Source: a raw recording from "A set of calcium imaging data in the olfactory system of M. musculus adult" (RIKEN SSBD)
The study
The authors use two-photon GCaMP imaging in living adult mice to record sensory neurons, their axon terminals in olfactory bulb glomeruli, and mitral/tufted cells, comparing activity during nasal airflow and during odors at several dilutions.

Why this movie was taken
It is one trial of a concentration series in one mouse, with 'Hex' (hexanoic acid or hexanal) at several dilutions, butyric acid and a no-odor blank. Here the label indicates Hex 1:900. The mouse is tracheotomized, with artificial sniffing, about 0.6 s per cycle (inferred). GCaMP3 (brighter when calcium rises) is in mitral/tufted cells, probably their dendrites in glomeruli (inferred). Both panels show the same 509 x 24 µm strip, 0.66 µm per pixel. Top: gray fluorescence. Bottom: dF/F against the mean of 48-53 s: black no change, red +30%, yellow +80%, white +150% or more, blue -25%, cyan -50%. Frames are 0.106 s apart, each the mean of 3 scans, covering 48.0 to 69.8 s of a 73 s recording. Odor times were not recorded; onset near 55 s is inferred from other trials in the series. Motion and bleaching are uncorrected.

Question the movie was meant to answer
Does mitral/tufted cell calcium change during the odor trial, where along the strip, when and in which direction, and does it follow the sniff cycle?

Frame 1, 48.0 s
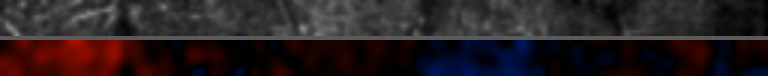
Mitral and tufted cells are the output neurons of the olfactory bulb. Each sends an apical dendrite into a glomerulus, where sensory axons sharing one odorant receptor release glutamate. Local interneurons can inhibit these dendrites, so an odor may raise calcium in one glomerulus and lower it in its neighbour. Sensory neurons also respond to air intake itself (PMC5179112), so each artificial sniff, about 0.6 s, can drive the circuit without odor. The trial asks how a dilution of Hex adds to that activity.

The cells are probably still in the pre-odor state, yet they are not uniform. GCaMP3 outlines fine, branching processes at one end of the strip and denser, mottled neuropil farther along, probably glomerular tufts separated by darker gaps that may be vessels or unlabelled cells. The end territory with the bright processes, about 80 µm long and so close to one mouse glomerulus (median about 78 µm, PMC12686850), averages about +12% relative to its own 48-53 s mean, while a territory past the middle is about 4% below its mean; most of the rest is close to baseline. The undersubtracted detector offset makes all such percentages too small. These territories may be at different points of a sniff-driven or spontaneous fluctuation, though movement or bleaching could contribute. One frame cannot show whether the difference follows the sniff.

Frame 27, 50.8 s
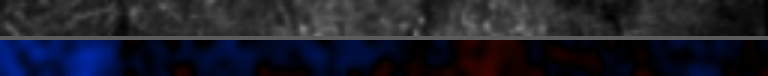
The mitral/tufted dendrites are being driven once per sniff by airflow, with no sign of an odor response. The end territory's calcium peaks at 48.6, 49.3, 49.8 and 50.4 s, a cycle of 0.6 s, while its level slides more slowly: peaks sink from about +14% to 0 and troughs reach about -10% by 50.1-50.7 s. The middle-facing half of the territory past the middle follows the same period with smaller swings, about ±4%, but peaks at 49.5, 50.1 and 50.6 s, nearly half a cycle after the end territory. The changes stop at the same borders, notably the dark gap beside the end territory, as expected if tufts within one glomerulus share receptor input and local inhibition while neighbouring glomeruli receive their own.

Opposite timing in different territories argues against a shift or focus change of the whole tissue, and reversal within each sniff argues against bleaching; local focus movement remains possible. Breathing alone is known to bring excitation followed by inhibition to these cells (PMC5179112), and unequal shares of the two could set the different phases. The slower slide is probably spontaneous or state-dependent. Later odor effects must exceed this range, about ±10-15% at the end and ±7% elsewhere.

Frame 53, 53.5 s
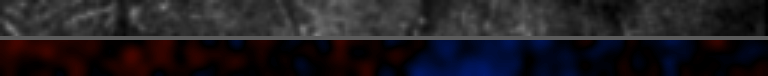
The mitral/tufted dendrites keep cycling around baseline with each sniff, and the territories hold their different phases. The end territory peaks at 51.1, 51.6, 52.2, 52.9 and 53.4 s, from about +1 to +7%, and falls to about -7 or -8% between peaks. The territory past the middle does nearly the reverse, peaking at 51.9, 52.5 and 53.1 s at only +6 to +8% and dipping as the end territory rises. The middle region leads the end territory slightly. Glomeruli whose receptors or inhibitory circuits respond at different points of the sniff would behave this way, and such steady opposition is hard to get from movement common to the whole strip.

The period is one sniff, about 0.6 s, rather than a multiple of it. The neighbour across the dark gap cycles almost with the end territory but has its own strength: at 51.7 s it makes its largest rise, about +7%, when the end territory does nothing unusual. It therefore probably receives separate input on a similar schedule. Nothing is sustained or large enough to suggest odor yet.

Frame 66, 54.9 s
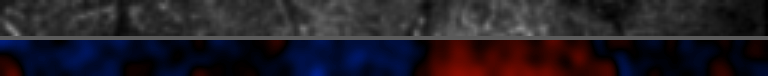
The mitral/tufted territory past the middle has just begun to brighten together, from about its mean at 54.8 s to +9% at 54.9 s, while the middle beside it falls to about -6%. The size only just passes the +8% seen at 52.5 s, and the timing is close to the territory's next sniff-driven peak, so this frame alone cannot separate the first odor-driven calcium entry from airflow. Onset is expected about now, and only a further rise or persistence would decide. The neighbour's dip needs no lateral inhibition, because the middle drops by the same amount once in every sniff.

Until then the airflow rhythm continues unchanged. The end territory peaks at 54.0 and 54.7 s at +5 to +6%, the middle just before it at 53.9 and 54.4 s, and the territory past the middle at 54.2 s, again nearly half a cycle later. These steady offsets probably reflect different receptor input and inhibition in each glomerulus, since movement common to the tissue would not keep neighbours out of step.

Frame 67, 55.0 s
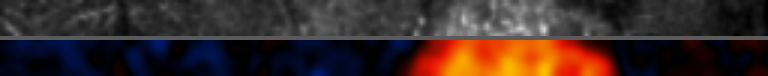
Odor-driven input has probably reached the mitral/tufted dendrites in the territory past the middle: within 0.1 s their calcium climbs from about +9% to +44%, with parts near +60%, far beyond the baseline range of about ±8% there. The rise already exceeds 25% along about 105 µm with a rounded border, while the rest of the strip stays near or slightly below baseline. That is wider than a typical mouse glomerulus (median about 78 µm, PMC12686850), so it may be one large glomerulus or two adjacent ones, whose sensory axons release glutamate together onto many tufts. Both halves start in the same frame, which suggests a shared odor volley. The processes visible at 54.9 s brighten almost in place, arguing for calcium entry rather than movement, and the steep rise suits near-synchronous firing during a single inhalation. It also shows that the small rise at 54.9 s was probably the foot of this response. The response must outlast a sniff to be secure.

The middle neighbour moves from about -6% to -3% just as this territory surges, following its usual sniff cycle, so no local inhibition is evident.

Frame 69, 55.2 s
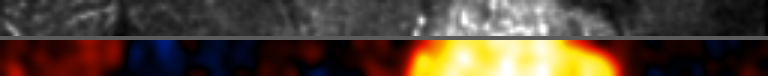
The mitral/tufted dendrites past the middle are still taking in calcium, now far above anything seen before odor: on average about +80% at 55.1 s and +105% by 55.2 s, with the core near +135%. Gains of about 35-40% per 0.1 s then drop to about 23%, as if the volley of receptor input from one inhalation is passing. GCaMP3 lagging behind calcium could also shape this curve.

The strongly active territory now spans about 135 µm, and its fine processes and edge puncta brighten in place, so the signal stays confined to what is probably one large glomerulus or two co-driven ones. The dimmer flank climbs almost in step with the core, which suggests shared input. Neighbours stay near baseline, so no lateral suppression is evident yet.

The end territory rises to about +11%, stopping at the dark gap. That is within its baseline range and falls where its 0.6 s rhythm predicts a peak, so it is probably airflow-driven rather than odor.

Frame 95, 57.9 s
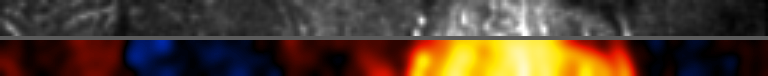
Odor-driven excitation of the mitral/tufted territory past the middle is now secure, and each sniff renews it. Calcium peaks at 55.7, 56.4, 57.0 and 57.6 s, averaging +120% at first and +106% by the last, and falls to +77-86% at 56.0, 56.7, 57.3 and 57.9 s. Each fall takes about a quarter of the signal in 0.3 s, slow enough for GCaMP3, which decays in about 0.22-0.25 s in heart cells (PMC4630588). These peaks come just before the end territory's instead of nearly half a cycle after, so odor input probably outweighs the earlier airflow timing.

Recruitment was not finished at 55.2 s: a thin core process stands out from 55.4 s and strengthens until about 56 s, and another just outside the far border climbs to about +35-40% with little sniff rhythm, perhaps through delayed or weaker input.

The neighbour across the dark gap dips only about 3%, but its sniff swing shrinks from about ±3% to under ±1%, and the tissue beyond the far border stops cycling. Both keep their rhythm at this time in a blank trial, so odor-linked inhibition or loss of airflow drive is likely. The end territory cycles between about +3 and +25% and the middle gains about 7%; similar rises occur in the blank, so odor is not needed.

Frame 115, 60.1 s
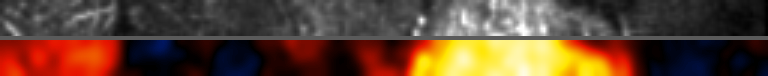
The odor-driven mitral/tufted territory is paced by the sniff, with calcium rising and falling on top of a level that never nears baseline. It peaks at 58.2, 58.8, 59.4 and 60.0 s and dips at 58.5, 59.1 and 59.7 s, one cycle per sniff. Each inhalation probably delivers a volley of receptor input before GCaMP3 and calcium can fully decay. The peaks average +106% at first and +96% by the end, down from +120% early in the response, and the troughs sink from about +77% to +66%. Receptor adaptation or growing inhibition could cause this gradual loss, since other territories do not dim with it.

The end territory peaks within about 0.1 s of these times, at +19 to +23% and then +30% at 60.0 s, above its baseline range. A blank trial lifts it to about +23% as well, so most of this is probably airflow or spontaneous drive, with weak odor input possible for the last peak.

The neighbour across the dark gap still cycles at only about half its earlier strength, and the tissue beyond the far border hardly cycles at all. Their levels are only 1-3% low, so the flattened rhythm is the better sign of suppression.

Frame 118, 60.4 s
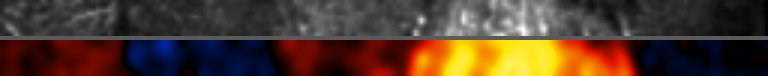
The mitral/tufted dendrites have just passed the trough between two sniffs, as receptor input pauses and calcium is cleared faster than it enters. The odor-driven territory drops from about +96% to +62% on average by 60.3 s, then turns up to about +70% at 60.4 s as the next volley probably begins. Its processes dim in place within unchanged borders, and a loss of about one third in 0.2 s is plausible for GCaMP3 decay. This trough comes about 0.6 s after the one at 59.7 s, strengthening the case for sniff pacing. Calcium remains well above baseline, so the odor response continues.

The end territory falls from about +30% to +15% and then +9%, and is still falling at 60.4 s, when the middle neighbour has already begun to rise. The territories therefore still follow slightly different phases. The end territory's high peak was brief, so it gives little evidence of sustained odor input. The neighbour across the dark gap moves from about -1% to -5%, the low part of its own sniff cycle, so this change alone is not evidence of inhibition.

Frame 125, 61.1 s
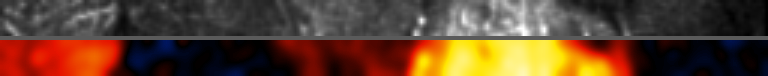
The odor-driven mitral/tufted territory goes through another rise and fall without losing its response, probably because the next inhalation brings a fresh volley of receptor input. Its calcium climbs to about +93% at 60.6 s, falls to +58% at 60.9 s and is back to about +83% by 61.1 s. The troughs at about 59.7, 60.3 and 60.9 s lie one sniff apart.

The 60.9 s fall is spread over 0.3 s and takes about a third of the signal, only slightly more than earlier falls, so calcium clearance and GCaMP3 decay can explain it without movement. The end and middle territories and the neighbour across the dark gap also near their own sniff troughs at about this time, so simultaneous dimming is expected. Successive peaks and troughs are still sinking gradually, so the response continues to adapt.

The end territory reaches about +18% at 60.7 s, on its rhythm, then climbs to about +32% by 61.1 s, its strongest signal yet, slightly above 60.0 s. Its branches brighten in place, and the rise stops at the dark gap. Two peaks above baseline range make weak or delayed odor input possible, but each lasts only one sniff.

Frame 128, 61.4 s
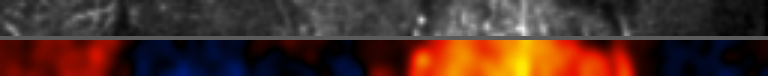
The mitral/tufted dendrites are losing calcium faster than receptor input replaces it, and this fall is already deeper than a usual sniff trough. The odor-driven territory averages about +83% at 61.1 s, +78% at 61.2 s, +65% at 61.3 s and +47% by 61.4 s, below the +58% trough at 60.9 s although the next trough was due only near 61.5 s. Drive from the odor may therefore be weakening, but one deep trough cannot yet prove it has stopped. Both halves fall together within unchanged borders. The thin core process keeps more, about +75%, and the process at the far border hardly changes, staying near +25%. Calcium is still well above the baseline range.

The end territory peaks at about +33% at 61.2 s and falls to +15% by 61.4 s, so its peak was again brief and fits airflow-paced input better than sustained odor drive. The middle region falls to about baseline and the neighbour across the dark gap to about -3%, both at the low point of their own sniff cycles, so no focus shift is needed to explain the shared dimming.

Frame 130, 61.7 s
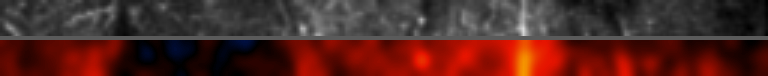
Odor-driven excitation of the mitral/tufted dendrites past the middle is collapsing. Their calcium falls without the usual upturn, from about +47% at 61.4 s to +34%, +23% and +14% by 61.7 s, as if the next volley of receptor input is missing. This decline halves the remaining signal about every 0.3 s, close to GCaMP3 decay elsewhere (PMC4630588), so input has probably ended rather than faded. The previous fall was then already its beginning. The thin core process stays highest, near +50%, perhaps through slower calcium clearance or continued firing.

Several neighbours rebound as it falls. The tissue beyond the far border, almost silent during the response, jumps from -1% to +8% within 0.1 s at 61.5 s, well beyond its baseline range of ±3%. The middle climbs from 0 to +17% and the neighbour across the dark gap from -3% to +6%. All three rise at the right point of their sniff cycle, but more strongly than before, so release from odor-linked inhibition or the return of airflow drive is likely. The same outward jump accompanies the collapse in two other Hex trials, so movement is an unlikely cause. The end territory rises to about +18%, as its rhythm predicts.

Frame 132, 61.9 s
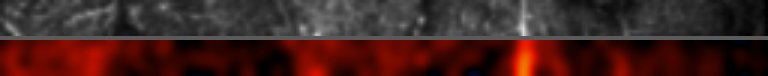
Odor-driven excitation of the mitral/tufted territory past the middle has now almost ended: most of its dendrites keep decaying from about +14% to about +7%, within the range they showed before odor. The earlier rhythm predicted a peak near 61.7-61.8 s, but calcium only declines. That missing rebound makes loss of receptor input, probably at odor offset, the better reading than another trough, and gives a response of about 6.5 s, or eleven sniffs.

The thin core process is the exception, easing only from about +50% to +42% as the tufts around it lose most of their remaining signal. Slower calcium clearance or continued firing in that dendrite could explain this.

The neighbour across the dark gap holds near +5% and the middle near +14%, both just past the rebound peak that accompanied the collapse, while the tissue beyond the far border slips from about +8% to +4%, the falling phase of a revived sniff cycle. The neighbour had been slightly negative and nearly flat throughout the response, so its prompt return argues against bleaching and fits release from inhibition or restored airflow drive. The end territory stays near +16%.

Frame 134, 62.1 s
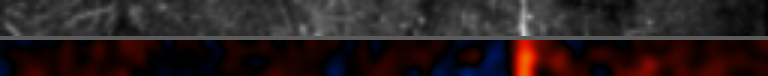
The mitral/tufted dendrites across most of the strip are back near baseline, but one dendrite still holds its calcium. In the formerly odor-driven territory, the middle-facing side averages about -1% and the far side about +5%, with no rebound, which further supports the loss of odor input.

The thin core process stays near +40% throughout, while the tufts beside it drop from about +4% to -4%. Slow calcium clearance alone should have brought some further decline, so continued firing or calcium entry in that dendrite gains weight. The neighbouring branches keep their positions, so a focus shift is less likely.

The end territory falls from about +16% to +2%, the middle from +14% to +1% and the neighbour across the dark gap from +5% to +1%. All are reaching the low point of their sniff cycle, 0.6 s after the troughs near 61.5 s, so airflow-paced input explains these shared drops without movement. The tissue beyond the far border has already turned upward again, to about +5%, as it begins another cycle.

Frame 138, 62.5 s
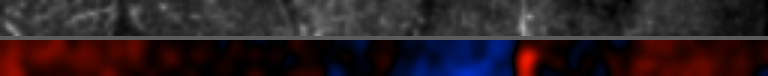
With odor drive gone, the mitral/tufted dendrites on the middle-facing side of the formerly active territory keep losing calcium, from about -1% to -9% by 62.5 s, while the far side stays near +1%. Post-odor inhibition of these tufts, or firing that pauses after strong excitation, could produce such an undershoot. It already passes the lowest baseline dips of about -7%, though bleaching or a small focus shift remains possible.

The thin core process finally fades in place, from about +39% to +19%. After holding for about 0.3 s, it now falls about as fast as the tufts did when odor input ended. Slow clearance would have smeared the whole decline, so this dendrite probably went on firing or admitting calcium a little longer and then stopped.

Elsewhere the sniff rhythm continues. The tissue beyond the far border rises to about +15% at 62.2-62.3 s and eases to +8%, one sniff after its 61.6 s peak and about five times its pre-odor swing, so it is in a strong post-odor rebound. The middle peaks at about +7% and the end territory at about +12%, also near 62.3 s. This rebound beside the undershoot argues against uniform movement.

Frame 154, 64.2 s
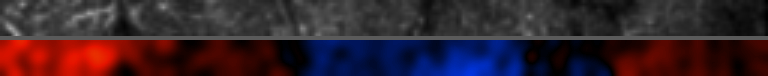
With odor drive gone, several territories return to airflow-paced calcium cycling. The end territory is high at 63.0, 63.6 and 64.2 s and low at 62.7, 63.3 and 63.9 s, one cycle per 0.6 s sniff. Two peaks are small, +6 to +7%, and the last reaches about +24%, brightening branches in place. Such a peak well after the odor response weakens the suggestion that those at 60.0 and 61.1 s carried odor input. The neighbouring tissue reaches +7% at the same time. Tissue beyond the far border keeps rebounding with each sniff, from about +15% at 62.9 s to +10% at 64.0 s, and the middle cycles while its level sinks to about -6%.

The formerly active territory's middle-facing side does the opposite: it settles at about -12% and almost stops cycling, with swings under ±1% compared with about ±4% before odor. A focus shift or bleaching would lower the level but should not erase the rhythm, and the same loss follows two other Hex trials but not a blank, so lasting post-odor inhibition or reduced input is the better explanation. The far side is only about 1-3% low.

The thin core process reaches baseline by about 63.1 s and then also drops below it.

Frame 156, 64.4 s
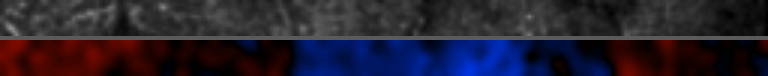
The end territory's mitral/tufted dendrites are in the falling phase of another airflow-paced cycle, probably because receptor input pauses between sniffs. Their calcium signal slips from about +24% to +21% at 64.3 s, then to +10% by 64.4 s, heading toward the trough expected near 64.5 s. The branches dim in place. The neighbour across the dark gap falls from about +7% to +3% and the tissue beyond the far border from +7% to +3%, both on their own sniff schedules, so shared airflow input explains the simultaneous decline. The speed is similar to earlier sniff falls and needs no movement, though a small focus change cannot be excluded.

The formerly active territory's middle-facing side does not join this fall, staying near -12 to -13% with almost no sniff rhythm. Reduced firing after the odor remains plausible. The middle region beside it is also negative, about -7 to -9%, but it still cycles with the sniff, so its tufts have kept their airflow input while their level has dropped. The two regions may therefore be depressed in different ways, with broader inhibition reaching the middle.

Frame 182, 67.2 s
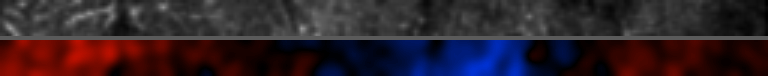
The end territory's mitral/tufted dendrites keep one calcium cycle per sniff after the odor, riding on a slower drift. They peak at 64.7, 65.3, 65.9, 66.6 and 67.1 s, exactly spaced by about 0.6 s, but the peaks vary from +16% at 65.3 s to only +3 or +4% at 65.9-66.6 s and back to +16% at 67.1 s. Airflow probably paces each cycle while spontaneous or state-dependent changes set its height; a similar drift was present before odor. The neighbour across the dark gap and the tissue beyond the far border cycle too, the latter with rebound peaks of about +8 to +11%.

The formerly active territory's middle-facing side stays at about -13 to -15%, about 5 s after its fall began, with almost no sniff rhythm. The middle region is at -3 to -10% but cycles regularly, so its apparent recovery near 67.2 s is the high point of a sniff cycle. The lowest zone is about 73 µm wide and ends sharply at the thin process. Loss of both level and rhythm in a zone with a glomerulus-sized border favors local post-odor inhibition or reduced input over bleaching or focus drift.

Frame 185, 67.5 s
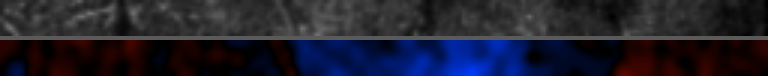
The end territory's mitral/tufted dendrites are in the falling phase of another sniff cycle, probably as airflow-driven receptor input pauses. Their calcium signal eases from about +16% to +15%, then falls to +8% and about +2% by 67.5 s. The branches dim in place. The tissue across the dark gap falls from about +5-7% to +1% and the tissue beyond the far border from about +6% to +3%, again on their own schedules, so shared airflow input is a sufficient cause and the rate matches earlier sniff falls.

The middle region also loses calcium signal, from about -1% to -8%, behind a sharp border; this is the low half of its sniff cycle, around a mean that has stayed below baseline. The formerly active territory's middle-facing side remains lowest, around -12 to -14%, and barely fluctuates. The tufts there have thus gone without visible sniff-driven calcium for about eight sniffs, while every neighbour has kept or regained its rhythm. A lasting post-odor reduction in that territory remains the most plausible reading.

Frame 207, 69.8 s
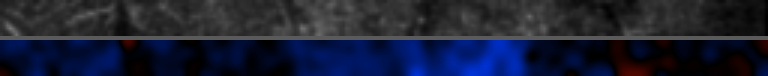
The end territory's mitral/tufted dendrites keep fluctuating within their baseline range, still paced by airflow. Their calcium signal peaks at 67.8, 68.3, 69.0 and 69.6 s, one sniff apart, at about +8, -1, +7 and +2%, with the deepest trough, about -11%, at 68.7 s. The weak peak at 68.3 s sits on a slow dip in level, so the rhythm is unbroken even when the average drifts. The neighbour across the dark gap cycles in step and peaks at +6 to +7% each sniff through 68.9 s, without that dip, so movement common to both cannot explain it.

The formerly active territory's middle-facing side remains at about -13%, some 7.5 s after the undershoot began, with sniff swings below ±1%. The middle region stays mildly negative but cycles. Bleaching would not remove the rhythm, so lasting inhibition or reduced sensory drive is more likely, though the lack of recovery leaves some focus drift possible. Tissue beyond the far border declines from about +6-8% toward baseline while still cycling, as if its rebound is wearing off. No second odor response appears.

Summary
Mitral and tufted cells receive glutamate from sensory axons in glomeruli, where local interneurons can inhibit them. Before odor every territory cycled once per 0.6 s artificial sniff, by about ±6% at the end and less elsewhere, with the territory past the middle nearly in antiphase to the end. From 54.9-55.0 s the dendrites of that territory, about 135 µm wide, brightened together, averaging +105% by 55.2 s and +120% at 55.7 s, probably because axons excited by Hex released glutamate onto many tufts at once. Calcium stayed high for about 6.5 s, rising and falling with each of eleven sniffs while peaks sank to +83%. It decayed from 61.2 s with a half-time near 0.3 s, probably after odor offset. One thin process held on until about 62.2 s. The middle-facing side then sank to about -13% and almost stopped cycling to 69.8 s. Tissue beyond the far border stopped cycling during the response and rebounded with each sniff from 61.5 s.

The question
Largely answered. Calcium rises strongly in one territory past the middle from 55.0 to about 61.9 s (compare 48.0, 55.2 and 61.4 s), and half of it then falls below baseline (62.5 and 69.8 s). Activity follows the sniff cycle: the end territory peaks every 0.6 s throughout, and the odor-driven peaks are one sniff apart but shifted by nearly half a cycle from before odor. A blank trial shows the airflow rhythm without this response, and trials labelled Hex 1:300 and 1:8100 repeat it. During the response, rhythm shrinks in the neighbour across the dark gap and vanishes beyond the far border, probably through inhibition or loss of airflow drive. The end territory's rise to about +33% is not secure, because the blank lifts it to about +23% too. Odor times and sniff trace were not recorded, and percentages are understated because the detector offset remains.

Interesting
1. The active territory may be two units. The undershoot stops midway, at the thin process, and the pre-odor rhythm is about three times stronger in that same half. Mouse glomeruli have a median diameter near 78 µm (PMC12686850). Moderately sure. Test: label glomerular borders and use weaker odors, since two receptors should differ in sensitivity; responses at 1:300 and 1:8100 are nearly equal, so these dilutions may be saturating.

2. One thin process keeps about +40% until 62.2 s, then falls about as fast as the tufts. Brief extra firing fits better than slow clearance, and the delay recurs in both other Hex trials. The delay is clear, its cause is not. Test: trace the process to its cell and record its spikes.

3. After odor one half stays low and loses its sniff rhythm while tissue beyond the far border rebounds. Both recur in the other Hex trials but not to this degree in the blank, so bleaching or drift alone is unlikely. Lasting inhibition or reduced sensory input could explain the low half, release from inhibition the rebound. Moderate confidence. Test: record longer, image sensory axons in the same glomeruli, and block GABA receptors.

